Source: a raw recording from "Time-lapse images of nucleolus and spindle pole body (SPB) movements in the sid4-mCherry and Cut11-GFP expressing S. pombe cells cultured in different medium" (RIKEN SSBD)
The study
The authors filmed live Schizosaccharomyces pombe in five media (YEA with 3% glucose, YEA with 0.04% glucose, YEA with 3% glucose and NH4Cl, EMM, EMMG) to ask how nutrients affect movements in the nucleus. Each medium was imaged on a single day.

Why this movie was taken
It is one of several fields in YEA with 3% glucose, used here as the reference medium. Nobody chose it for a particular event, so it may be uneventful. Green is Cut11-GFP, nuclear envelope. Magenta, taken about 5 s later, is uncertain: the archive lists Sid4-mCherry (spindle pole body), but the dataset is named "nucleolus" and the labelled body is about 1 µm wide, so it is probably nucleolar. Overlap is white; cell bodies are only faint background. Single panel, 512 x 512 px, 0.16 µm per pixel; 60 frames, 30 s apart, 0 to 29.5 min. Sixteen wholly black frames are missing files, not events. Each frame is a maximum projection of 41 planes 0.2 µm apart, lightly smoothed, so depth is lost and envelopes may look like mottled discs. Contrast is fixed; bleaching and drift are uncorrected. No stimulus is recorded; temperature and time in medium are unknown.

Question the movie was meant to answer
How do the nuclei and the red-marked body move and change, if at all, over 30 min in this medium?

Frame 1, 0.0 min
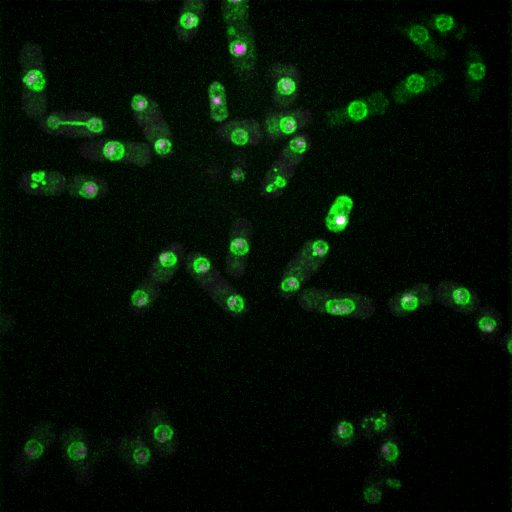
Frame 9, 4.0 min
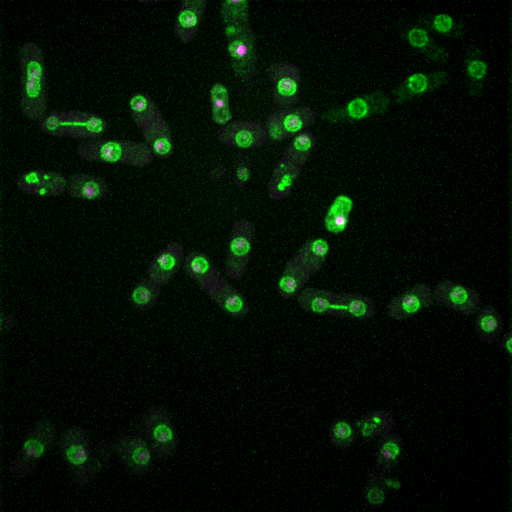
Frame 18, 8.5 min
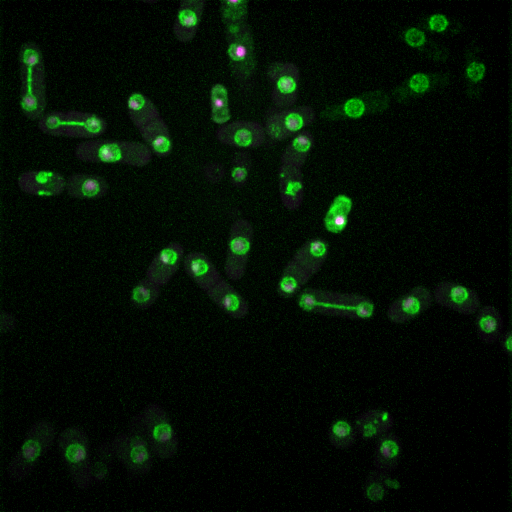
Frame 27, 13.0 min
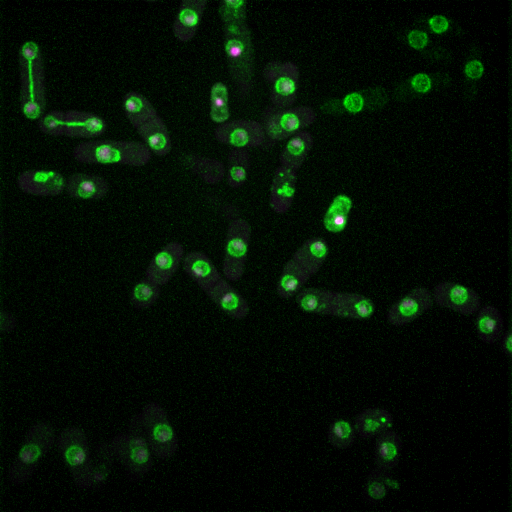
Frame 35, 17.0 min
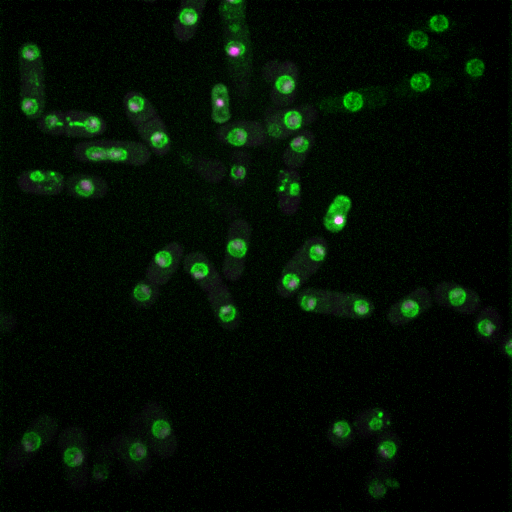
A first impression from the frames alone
Cells with shattered Cut11 sit end to end with a neighbour that has a normal nucleus, and keep rearranging their clumps. Frames: each clumped cell adjoins a cell with an ordinary round Cut11 ring, and the far-left and central ones look like sister pairs. The clumps split, merge and shift for the full 30 min without forming a ring, and no clear patch of the second marker is seen. In the central cell, and perhaps the left one, a faint diffuse second-marker haze fills the cell end. Inference: one sister may have lost its nuclear compartment, releasing nuclear contents into the cytoplasm, or have become anucleate after a faulty division while inheriting pore clusters. The one-sided fate would be the interesting part, but kinship is not shown and there are only three cells.

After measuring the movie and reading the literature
Three yeast cells with no normal visible nucleus
Three yeast cells in one field show no normal nucleus or nucleolus for 30 minutes but keep ordinary amounts of a nuclear-envelope protein in shifting clumps; one of them is seen separating from a sister that looks normal, and the cause was not filmed.

What cannot be tested comes first: the movie has no DNA, import or viability marker, and none of the three founding divisions was filmed. 'No nucleus' therefore means no normal envelope and no nucleolar body; absence of chromosomes is inferred.

Within that limit the observation holds in 3 of 3 cells. The red body, probably the nucleolus, never exceeds four times cytoplasm in any of 44 frames, while the same measure finds it in 15 of 15 nucleated cells. Cut11 sits in clumps that change faster than ordinary nuclei: 30-s similarity 0.925-0.945 against 0.959-0.978, a modest but complete separation (pictures). Projected Cut11 is within the range of nucleated cells. Maximum projection, light smoothing and clipping at the display maximum distort both shape and amount, so separate clumps could be joined in depth and amounts are approximate. They could not easily hide a whole nucleolus in three cells while showing it in 15 others.

Kinship is proven in 1 of 3: the central cell and its nucleated partner share a septum and then separate. The left pair are probable sisters. The lower-right cell touches two nucleated cells and cannot be assigned.

The leak reading is not supported. Cytoplasmic red is above the partner in only 1 of 3 cells. The central cell has a brighter end for part of the movie, but its overall level is below its sister's. An old leak, since diluted, remains possible.

A faulty division is my best guess, about 50 %. In its favour, the left partner has a large red body and nucleus, and another cell in the field has a bridge of nearly constant length broken near an off-centre septum, with unequal daughters. Against it, partners or neighbours are not enlarged for the other two cells, the abnormal division left both daughters nucleated, and Cut11 is too plentiful for simple bridge scraps. Later collapse of a nucleus is nearly as likely, about 35 %. Two of the three cells keep a speck about 0.5 um wide that may be a spindle pole body or a nucleolar remnant.

None of 5 other movies shows an equal case by eye; two weak candidates exist, and the automated count failed.

The record does not mention this and no source paper was found. The nearest paper opened, PMC7814194, describes nucleated and anucleate daughters in a mitotic mutant. This is thus a new case of a known kind. The possible novelty is narrow: the persistence and motion of Cut11 clumps in three cells without a visible nucleus.

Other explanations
1. A daughter received a nucleus that later collapsed (about 35 %). For: Cut11 level like a nucleated cell (3 of 3), a speck that could be a nucleolar remnant (2 of 3), partner not enlarged (central). Against: collapse not seen; cytoplasmic red above the partner in only 1 of 3, though dilution or breakdown could hide a release.
2. General dying (about 10 %). For: viability untested. Against: the shrunken bright cells in the field look different and keep a red body; the clumped cells keep an ordinary outline and cytoplasm.
3. Intact nucleus hidden by focus, projection or smoothing (under 5 %). Against: 8 um projected depth, same frames show bodies in 15 of 15 compared cells.
4. Normal mitosis: no; no progression in 30 min, while normal anaphases run in the same movie.
Speck identity (SPB or nucleolar fragment): cannot tell.

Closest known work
Nearest opened: PMC7814194 (keyword passages). cut7 mutants at 36 C with Cut11-mRFP: displaced nucleus, septation into a nucleated and an anucleate compartment, the anucleate one dies. Same: one-sided loss of the nucleus. Differs: mutants; the passages read do not describe Cut11 clumps in the anucleate cell.
PMC6037054 (opened, passages): 'cut' defects of lipid mutants rise after shift to YES and are suppressed by EMM or NH4Cl; similar media to this dataset. Differs: mutants, DNA stain on fixed cells. Only a lead.
PMC2953530 (opened, passages): Cut11-GFP shows nuclei pinching into pieces without spindles. Differs: mutants and drug; the pieces hold DNA.
PMC11253665 (opened, passages): nuclear leakage when Bqt4/Lem2 are impaired. Differs: engineered mutants, a nucleus remains.
PMC13201548 (not opened; search result): nucleophagy in starved cells.
Left as new: only the level and movement of Cut11 in cells with no visible nucleus, 3 cells. Full texts were not read throughout, so even this may be in print.

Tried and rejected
Excess haze as leaked nuclear content: above partner in 1 of 3, within the normal range in cells of the same area. Doubled partner nucleus: 1 of 3. Automatic search for cells lacking a red body: failed on known positives. Crops of a check misplaced, replaced by a check. Nucleus table crashed in a check, rerun in a check. Central-cell track of a check slipped, rerun in a check. Eight literature searches returned nothing on Cut11 in anucleate fission yeast cells.

